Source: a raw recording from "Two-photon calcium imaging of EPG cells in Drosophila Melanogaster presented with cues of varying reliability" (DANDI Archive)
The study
The authors image EPG neurons, the head-direction (compass) cells, in head-fixed flies walking on an air-supported ball with a visual stripe and/or wind as direction cues. They ask how cue reliability shapes the head-direction signal and how cues are combined and learned.

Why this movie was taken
It is one of many recordings, here an adult female (fly 43, 60D05/GCaMP7f) in a final block with a bright stripe alone, in closed loop (moving with the fly's turns), after a stripe-plus-wind block. The protocerebral bridge runs across the frame; each half maps the full circle of directions. GCaMP7f brightens with calcium. Top: fluorescence. Bottom: rise above each pixel's 20th percentile, which also shows leftover brain movement. Two-photon, mean of 12 planes, 3 volumes averaged per frame (about 0.33 s), 183 frames, 0 to 59.49 s; motion-corrected in plane, smoothed, fixed contrast, no stated bleaching correction. Scale not recorded; the view is rotated and may be mirrored. Recorded heading, sampled every 1.5 s, stays within 1 degree of start until 22.5 s, varies between +8 and -8 degrees from 24 to 30 s, then holds at -8 to -9. The excerpt was not chosen for its content and may be uneventful.

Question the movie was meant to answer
Where is EPG activity in the bridge, and does it change over time or with the fly's heading?

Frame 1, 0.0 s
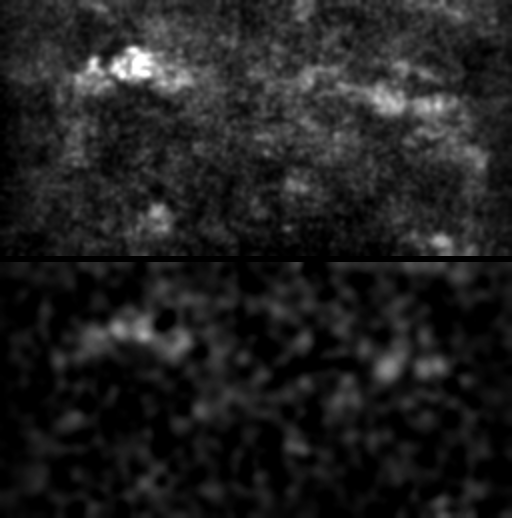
EPG neurons, the fly's compass cells, are holding one heading estimate as two bumps of calcium activity, one in each half of the protocerebral bridge. GCaMP7f is brightest in a cluster of neighbouring glomeruli in one half, with a weaker pair of patches in the opposite half, while the midline between them is dim. In another recording from this fly the brightest of these glomeruli are only about a third to a half as bright when the bump sits elsewhere, so their brightness here is probably mostly a standing bump rather than resting indicator. The unequal halves could still reflect uneven expression or depth as much as firing.

From other work, each EPG neuron receives input in a wedge of the ellipsoid body and sends its axon to a bridge glomerulus, so the single bump on the ring is copied into both halves (PMC9477501). Recurrent excitation and broad inhibition, partly through Delta7 neurons in the bridge, sustain the bump; PEN neurons shift it when the fly turns, and ring neurons anchor it to visual and wind cues through plastic inhibitory synapses. Isolated spots away from the bridge may be EPG cell bodies.

Here the stripe remains after wind is removed, which tests how well vision alone anchors the compass. Recorded heading is almost constant at first, so a stable compass should keep these bumps in place; one frame cannot show that yet.

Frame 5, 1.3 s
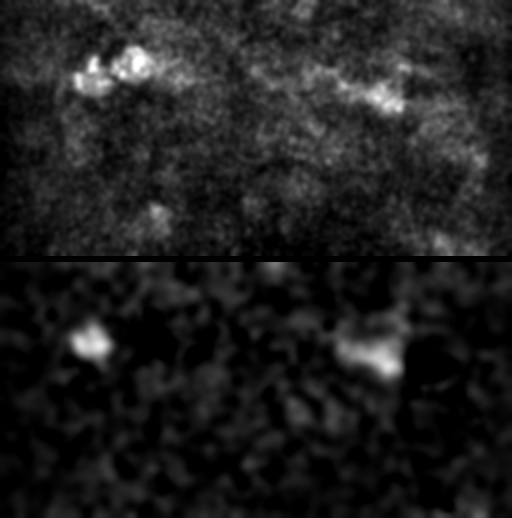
The EPG network nudges its paired bumps along the bridge, although recorded heading stays within 1 degree. In one half, calcium above baseline leaves the inner glomeruli and gathers in the outer, lateral one; in the other half the outermost patch fades while its neighbour toward the midline brightens. Lateral on one side and medial on the other is the same direction along the bridge, as expected when one ring bump rotates and is copied to both halves. The shift is not smooth: activity spreads back inward at 0.7 s, then sharpens by 1.3 s. Counting the whole bump, not just the part above baseline, it moves by only about 15-20 degrees of compass angle, less than half a glomerulus.

The compass is therefore probably jittering or drifting, perhaps through unequal PEN drive or weak visual anchoring, while competition through Delta7 inhibition may sharpen the flank. Tissue movement is less likely because the cell-body-like spots hardly move.

The glomerulus brightest at 0.0 s stays bright but no longer exceeds its baseline. That baseline probably already contains the standing bump, so the core has not fallen silent.

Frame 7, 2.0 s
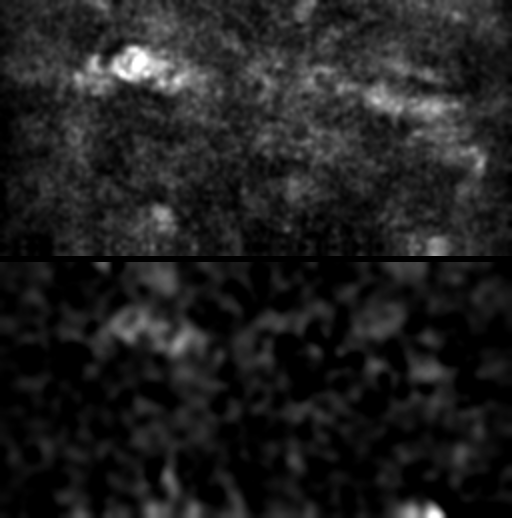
The part of the EPG bumps that rises above baseline weakens, broadens and swings back in the direction opposite to the earlier shift. Both first dim nearly in place by 1.6 s, the medial patch in one half more than the lateral glomerulus opposite. By 2.0 s, calcium above baseline in the brighter half has left that outer glomerulus for the next two toward the midline, while in the other half a weak patch appears further lateral. Medial on one side and lateral on the other again fits rotation of a single ring bump.

In other work, neighbouring glomeruli in one half represent headings about 45 degrees apart (PMC5440168). The whole bump swings by about 20 degrees, under half a glomerulus but still more than the recorded change of 1 degree. The reversal favours a bump jittering about one estimate over the steady drift suggested earlier. Some dimming may reflect brain movement, since edge signal suggests a registration shift, but the brightest glomerulus stays in place while its neighbours change oppositely.

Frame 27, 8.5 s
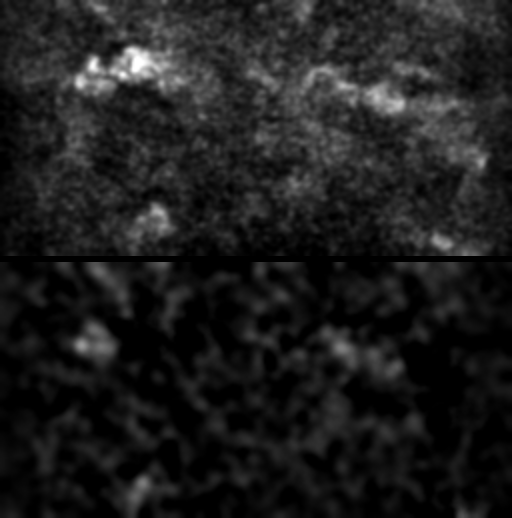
The EPG network keeps its standing bumps while the activity riding on them flickers, and twice it leans back toward the position of 1.3 s, although recorded heading still stays within 1 degree. Calcium above baseline fades from the inner glomeruli after 2.9 s and is faint until about 6.2 s. At 6.5-6.9 s the lateral glomerulus of the brighter half and the medial patches opposite are active for two frames, then fade by 7.5 s; the same pairing returns at 8.2-8.5 s, as the glomeruli lateral to those patches dim.

These returns strengthen the idea of a bump jittering about one position, and the matched side-specific shift again fits one rotating ring bump. Each lean amounts to only 10-15 degrees of the whole bump. In other work, EPG bump amplitude rises with turning velocity (PMC5440168), so low PEN drive in a fly that is not turning could explain the weak modulation; walking is not shown. The brightest glomerulus never dims much and its baseline is well above the bump-free level of this fly's other recording, so a bump that sits where it usually does is being subtracted. The cell-body-like spots also change shape by 8.5 s, so brain movement may contribute.

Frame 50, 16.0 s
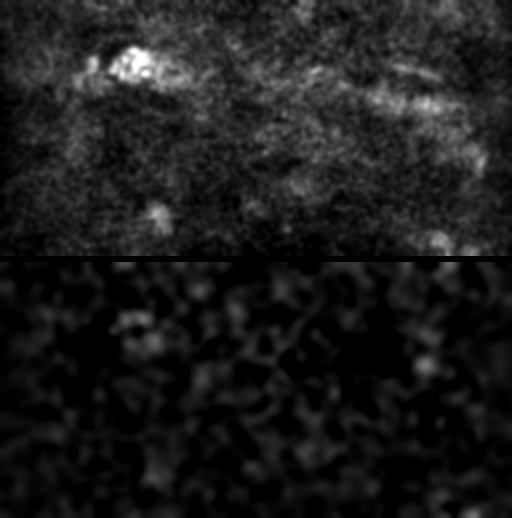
The EPG bumps jitter in brief steps around one standing position while recorded heading stays within 1 degree. The lateral arrangement of 8.5 s is gone at 8.8 s, back at 9.8 s, and reversed at 10.8 s, when calcium rises just inside the core of the brighter half and in the lateral patch opposite. Elevation is then faint until 14.4 s; at 14.7 s the lateral glomerulus and a medial patch opposite are active for one frame. By 16.0 s both have dimmed, and calcium rises around the inner, brightest glomerulus and in the next lateral glomerulus opposite, much as at 2.0 s.

Most of these excursions last one or two frames and move the whole bump by about 10-15 degrees to either side. Repeated returns weaken steady drift and favour a compass hovering around one anchored estimate, probably jostled by noise or brief PEN input. A sideways brain shift would also move both bumps the same way, but the tissue around the bridge does not travel. Focus changes could still alter brightness, and the incomplete rim around the brightest glomerulus makes its rise less certain.

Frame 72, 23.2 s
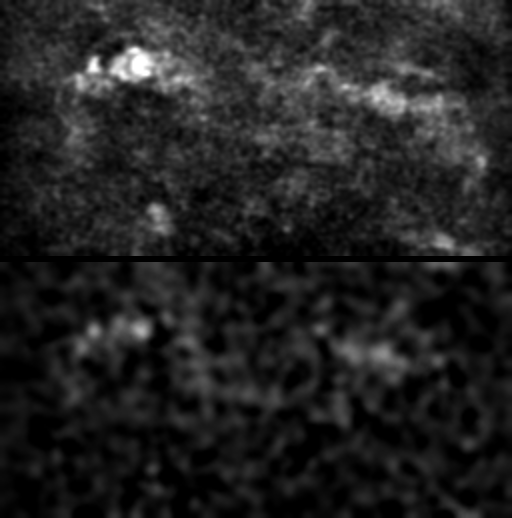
The EPG bumps settle for several seconds near the inner side of their range, then begin to shift outward. From about 17 to 22.6 s, weak but recurrent calcium occupies the core and the glomerulus just inside it in the brighter half, paired with the lateral patch opposite, for example at 19.0 and 20.6 s; the whole bump varies there by only about 4 degrees. This is the steadiest hold so far, as expected of a stripe-anchored compass in a fly that is not turning. By 23.2 s activity above baseline has moved outward in the brighter half, to its brightest glomerulus and the small lateral ones beside it, and toward the midline in the other half, a rotation of about 10 degrees that again matches one ring bump.

Recorded heading is still within 1 degree at 22.5 s and has changed by 24 s, so the outward shift may overlap the onset of turning. PEN input or arousal before walking could drive it, though similar shifts occurred without turning. A faint rise between the bridge halves suggests that movement or focus also contributes at 23.2 s.

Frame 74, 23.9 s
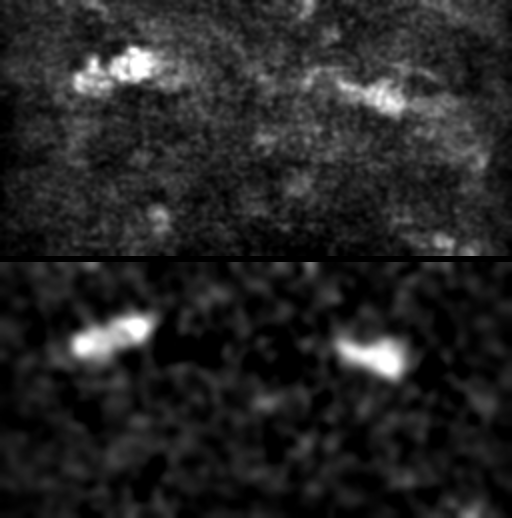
The EPG network is amplifying its paired bumps almost in place, producing two strong, compact peaks within 0.7 s. Calcium rises modestly by 23.5 s, then jumps by 23.9 s, across the brightest glomerulus and its lateral neighbours in one half and the medial patches opposite. The inner glomeruli of the first half and the lateral ones of the other dim, so a bump that was already standing gains contrast rather than the whole bridge brightening, as expected if recurrent excitation grows while inhibition, probably partly through Delta7 neurons, suppresses the flanks. The whole-bump signal is now about half as large again as before the surge.

The surge falls close to the first recorded heading change, between 22.5 and 24 s. In other work EPG bump amplitude rises with turning velocity (PMC5440168), so PEN input or arousal could be raising the gain, though this sampling cannot show which came first. Turns of a few degrees would be hard to see as a shift between glomeruli. Movement now looks a weaker explanation: the faint rise between the halves has gone by 23.9 s and the cell-body-like spots barely move while both bumps grow.

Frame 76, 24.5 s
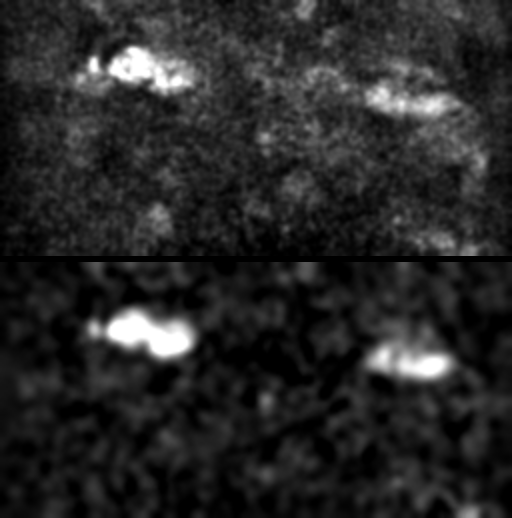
The EPG bumps rotate by about 25 degrees of compass angle, a little over half a glomerulus, in about 0.6 s while staying strong, the clearest handover so far. In the brighter half, calcium drains from the small lateral glomeruli and fills the glomerulus just inside the brightest one; opposite, the most medial patch fades as a more lateral one rises. At 24.2 s the trailing and leading edges are both partly active, and by 24.5 s the leading side dominates. The core glomerulus stays bright throughout, so a broad bump is sliding rather than collapsing and re-forming.

Recorded heading has begun to vary, reaching -3 degrees at 24 s. In this fly's other recording, falling heading moves the bumps this same way, so PEN input from a turn probably pushes the leading edge while inhibition silences the trailing one. Bridge EPG calcium lags heading by about 0.2 s in other work (PMC10881393). The shift still exceeds the recorded change, however, so either a brief turn fell between heading samples or the compass overshot its weak visual anchor. The cell-body-like spots barely move, making brain movement an unlikely explanation.

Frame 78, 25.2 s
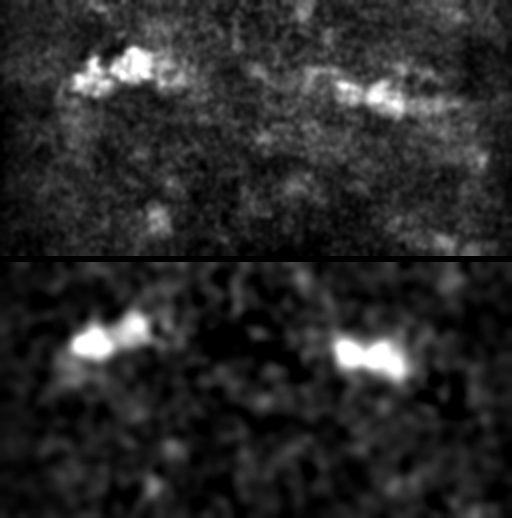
The EPG bumps reverse their last rotation, swinging back by about 24 degrees, roughly half a glomerulus, mostly within a single 0.33 s step. At 24.8 s both still largely hold the earlier arrangement, with only faint calcium at their new leading edges, lateral in the brighter half and medial opposite. By 25.2 s the lateral glomerulus of the brighter half is strongly active while the inner one has nearly emptied and the core is slightly weaker; opposite, two medial patches are bright and the lateral part has faded. The matched handover again fits one ring bump, now near its position at 1.3 and 8.5 s.

Calcium lost this fast suggests that inhibition, probably partly from Delta7, nearly silenced the trailing EPG cells, with the indicator's decay hiding the true speed. Recorded heading swings from -3 degrees at 24 s to +8 at 25.5 s, and in this fly's other recording rising heading moves the bumps in this direction, so PEN input from a turn is the likeliest cause. A return towards the visual anchor after overshoot is also possible. The shift is about twice the recorded turn, and the cell-body-like spots stay nearly still.

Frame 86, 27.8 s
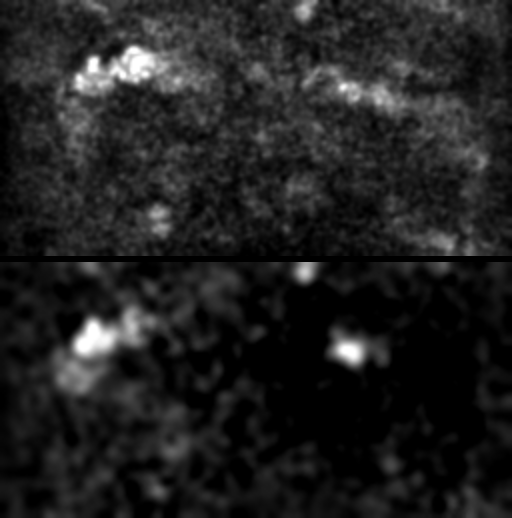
The EPG network holds its bumps near one position for about 2.5 s, the longest strong, stable stretch since the surge, before the last frame weakens one of them. Calcium stays high in the lateral glomerulus of the brighter half and in the medial pair opposite, apart from a dip in the core at 25.5-25.8 s; the whole bump varies by under 10 degrees. Recurrent excitation and stripe input could together sustain this. The compass does not visibly follow the recorded return of heading from +8 to +1 degree between 25.5 and 27 s, perhaps because so small a turn is lost in a broad bump.

From 26.5 s, faint calcium appears further lateral in the brighter half. Opposite, the outer patch of the pair fades by 27.5 s and nearly vanishes by 27.8 s, leaving the medial one. This matches slight further rotation, perhaps driven by PEN input.

The last step is less certain: tissue around the weaker bump falls below baseline too, and the cell-body-like spots change shape or brightness, so a tilt or focus shift probably exaggerates its loss. The other bump dims much less, arguing against a purely neural collapse.

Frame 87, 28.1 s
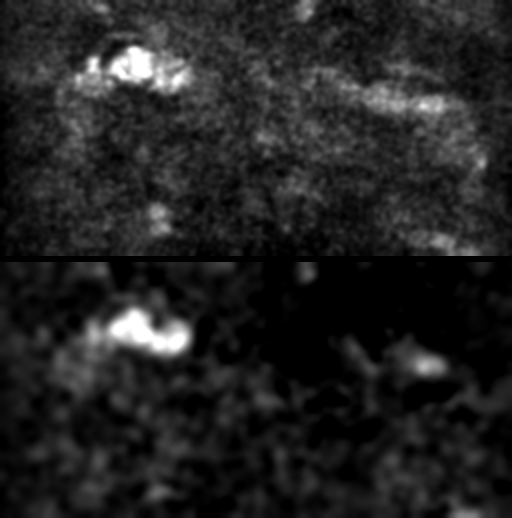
The EPG bumps swing back by almost 30 degrees, about two thirds of a glomerulus, within a single 0.33 s step, the largest one-step reversal so far. In the brighter half, calcium leaves the lateral glomerulus, where only a faint residue remains, and fills the core and the glomerulus just inside it. Opposite, the medial patch fades to a trace and a clearly more lateral one lights up, skipping most of the tissue between. The matched handover again fits one ring bump rotating, and it ends the slight drift the other way suggested at 27.8 s.

An abrupt burst of PEN input from a turn, with Delta7 inhibition silencing the trailing cells, could explain this. Recorded heading falls from +1 degree at 27 s to -6 at 28.5 s, which is the right direction by this fly's other recording but a smaller change. The samples are too sparse to exclude a brief larger turn, and a jump of the bump itself is also possible.

Glomeruli exchange brightness while the cell-body-like spots stay in place, so sideways movement is unlikely. Tissue around the weaker bump is still partly below baseline, so focus may blunt its amplitude.

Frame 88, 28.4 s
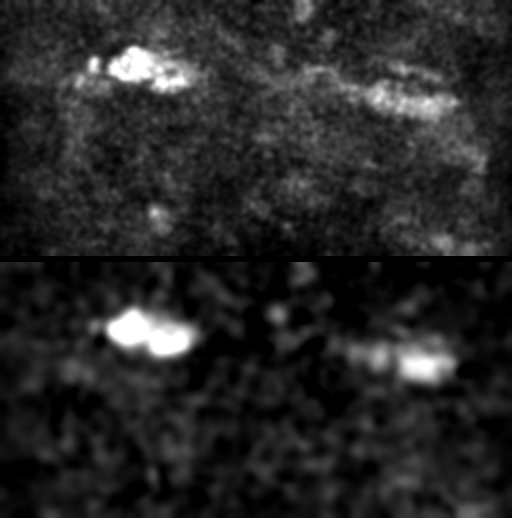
The EPG bumps settle at the position reached by the last reversal and strengthen there, so the swing was a real relocation that lasted at least two frames. In the brighter half, calcium stays high in the core and the glomerulus just inside it, which fills further, while the residue in the small lateral glomeruli fades. Opposite, the lateral patch brightens and broadens, mostly toward the midline, with a weaker rise just medial to it.

Recurrent excitation is probably consolidating the new bump after a brief PEN push, while inhibition, partly through Delta7, finishes silencing the trailing cells. GCaMP7f's slow rise could also make activity already present at 28.1 s peak now.

Part of the weaker bump's gain is probably optical: the surrounding tissue has returned from below baseline and faint strands toward the midline reappear. The 28.1 s impression that this bump skipped the tissue between may therefore have been exaggerated by focus. Growth in the brighter half is smaller but consistent with a real increase.

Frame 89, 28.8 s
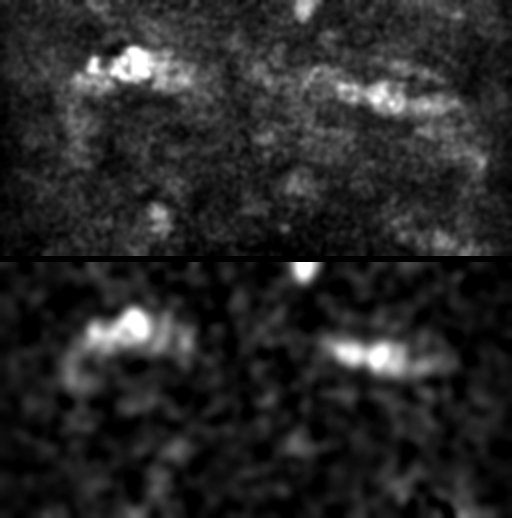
The EPG bumps swing back about 17 degrees within one 0.33 s step, so the position that seemed to be consolidating at 28.4 s was held for only two frames. In the brighter half, calcium drains from much of the glomerulus just inside the core and rises in the small lateral glomeruli, with a faint tail along the outer arm of the bridge. Opposite, the lateral patch falls to a weak residue while two medial patches brighten. The core stays active, so a broad bump has rotated part of the way back, to a point between its arrangement at 28.4 s and that at 25.2-27.8 s.

Stopping between the two earlier positions suggests a bump that can rest at intermediate angles, as a continuous compass should, rather than one snapping between favoured states. Brief PEN input or noise could have displaced it. The faint trailing signal may be GCaMP7f still decaying in newly inhibited cells.

A cell-body-like spot at the tissue edge brightens abruptly. In this fly's other recording that spot tends to brighten when the bumps lie farther along the bridge, so it may be an EPG cell body rather than a sign of movement. Focus may contribute, but it would not easily explain neighbouring glomeruli exchanging brightness in both halves.

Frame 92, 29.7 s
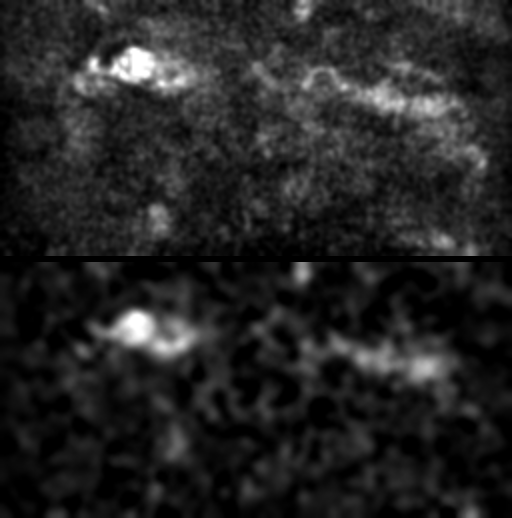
The EPG bumps rotate back by about 10 degrees, this time sliding over about 0.9 s rather than flipping in one step. In the brighter half, the small lateral glomeruli stay active at 29.1 s, fade by 29.4 s and are nearly empty by 29.7 s, while the core stays bright and calcium fills the glomerulus just inside it. Opposite, activity first spreads laterally from the medial pair, then evens out and weakens, and by 29.7 s the lateral patch leads. The order suggests that the leading edge is recruited before inhibition silences the trailing cells, perhaps under modest, sustained PEN input from a slow turn: recorded heading falls from -6 to -8 degrees between 28.5 and 30 s, the right direction by this fly's other recording.

The smooth passage through intermediate angles fits a continuous ring better than two discrete resting states. The weaker bump's lower peak may be partly focus, since rim-like outlines and faint strands appear near the midline at 29.7 s, but focus alone would not explain the opposite changes in neighbouring glomeruli.

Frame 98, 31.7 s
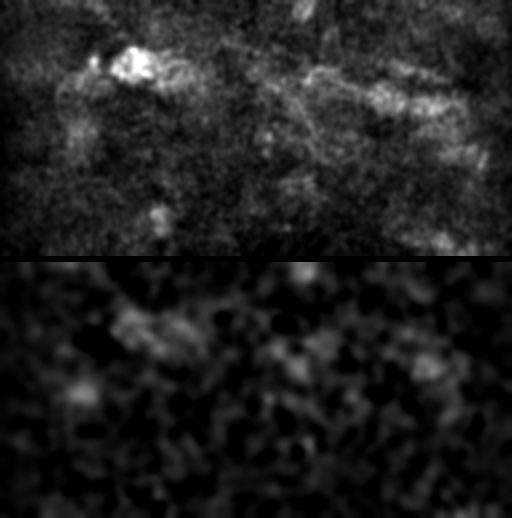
The EPG network completes its latest rotation, holds the new position to within about 6 degrees until 31.4 s, then dims abruptly in one 0.33 s step. By 30.4 s, calcium opposite has withdrawn from the medial part and narrowed to the lateral patch. In the brighter half it stays in the core and the glomerulus just inside it, as the small lateral glomeruli return to baseline. The bumps were already weaker here than at 28.4 s, so the surge had begun to ebb before this last step.

Recorded heading stops varying around 30 s, so the settled bump fits an end to turning, with recurrent excitation and the stripe probably holding it. At 31.7 s both bumps fade nearly in place: the rise just inside the core more than halves, while the core and the lateral patch opposite lose about a third. Walking-related drive may be falling, though walking is not shown. GCaMP7f decay alone would hardly drop so far in one step; fine strands appear near the midline and tissue along the outer arm brightens, so a focus shift probably exaggerates the fall.

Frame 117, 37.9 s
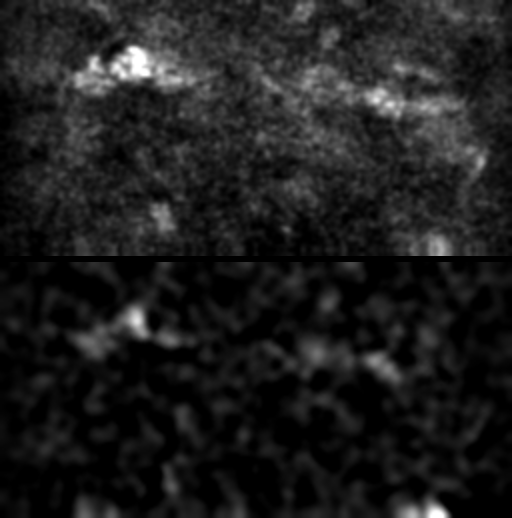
The EPG bumps recover at once from the dip at 31.7 s, ebb gradually to their pre-surge level, then shift slightly outward, although recorded heading holds at -8 to -9 degrees. By 32.0 s calcium is back in the core and the glomerulus just inside it, with the lateral patch opposite, so the single-frame drop was largely a passing focus shift. That arrangement persists in place while fading over about 3 s, until roughly 35 s, as expected if the drive that accompanied turning withdraws slowly and the stripe and recurrent excitation hold the position.

By 36.0 s the signal above baseline is faint and fragmented, but the glomeruli beneath it remain about as bright as before the turns, so a standing bump probably persists. By 36.9 s calcium rises at the lateral side of the core. At 37.9 s the core and small lateral glomeruli are active, matched opposite by patches nearer the midline, a shift of the whole bump by 10-15 degrees from 32-35 s. Without a recorded turn, this favours jitter or slow drift, perhaps from noise or small PEN inputs.

Cell-body-like spots change markedly from 36.0 s, one brightening strongly at the tissue edge, so tilt or focus may contribute. The matched medial and lateral changes still make some real rotation likely.

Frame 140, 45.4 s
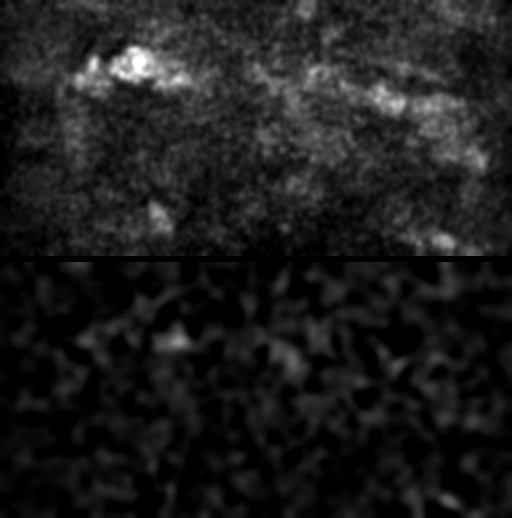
The EPG network holds its standing bumps in place while the activity riding on them stays faint, and recorded heading holds at -8 to -9 degrees. Calcium above baseline in the brighter half still rises in patches beside and inside the core at 39.2 s, but is barely elevated by 40.5 s. A faint rise at 41.8 s, with a weak lateral patch opposite, has mostly faded by 42.8 s. The brief outward shift of 37.9 s has therefore gone, and the whole bump stays within about 4 degrees of its mean, close to where it stood before any turning.

At 45.4 s a small patch rises just inside the core, while the opposite half shows only a diffuse rise near the midline. The two halves still agree in position to within their usual frame-to-frame scatter, so the missing partner need not mean that the shared bump has broken up; midline strands suggest that focus contributes.

A fly that is not turning would give little PEN drive, leaving recurrent excitation and the stripe to hold a modest bump. The core stays bright without exceeding its baseline because the bump rarely leaves it, so that steady brightness is probably the heading signal itself.

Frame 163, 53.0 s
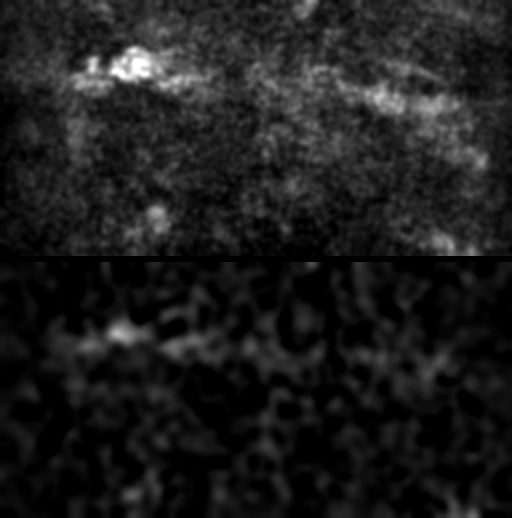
The EPG network keeps its standing bumps, with small fluctuations and one clear excursion, while recorded heading holds at -8 to -9 degrees. At 46.7 s a medial patch brightens in the weaker half, with only a faint lateral rise opposite; by 48.0 s the core and small lateral glomeruli of the brighter half are active, before activity turns diffuse at 49.0 s.

At 50.3-51.3 s calcium rises along the brighter half's outer arm and in a broad area near the midline of the other half. Both halves shift together, by roughly 12-18 degrees, for about four frames, which fits one ring bump rotated outward to about where it stood at 25.2-27.8 s, though far weaker. By 51.6 s activity is back at the core, and by 53.0 s also just inside it, with only a faint lateral rise opposite.

Low PEN drive probably leaves the bump shallow, so noise or small inputs can push it for a second before the stripe or the ring's own dynamics bring it back. Outer-arm tissue also brightened in the suspected focus shift at 31.7 s, but the agreement of both halves and the longer duration make a neural shift more likely here.

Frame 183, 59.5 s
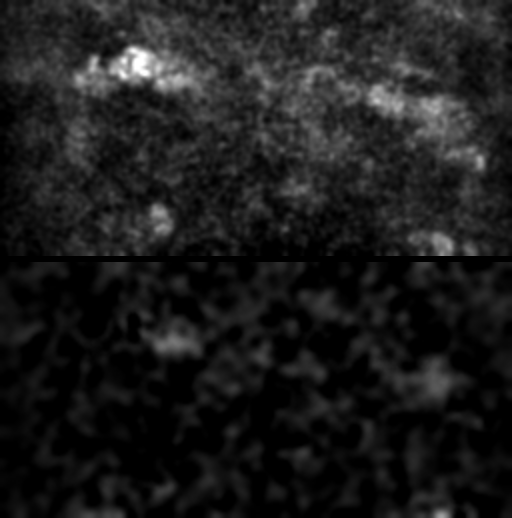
The EPG network ends the recording with its standing bumps still in place and only faint activity riding on them. The core activity of 53.0 s breaks up by 53.9 s and stays diffuse at 55.2 s. At 55.9-56.2 s calcium rises in the lateral glomeruli of the brighter half and then toward its outer arm, with patches toward the midline opposite at 56.2 s, a weaker echo of the pairing at 50.3 s. At 57.2 s the halves disagree for a frame or so: a medial patch opposite is strongest while the brighter half is active inside its core. By 59.5 s a small rise just inside the core is matched by a lateral patch opposite, close to the arrangement at 30.4 s.

Heading stays at -8 to -9 degrees, and the whole bump stays mostly within 10 degrees of its mean, so these flickers are probably noise on a compass that is holding its estimate, although a cell-body-like spot changes shape at 59.5 s and focus may contribute. Across the movie, the bump strengthens and swings most during the period of recorded turning, and keeps nearly the same position before and after it.

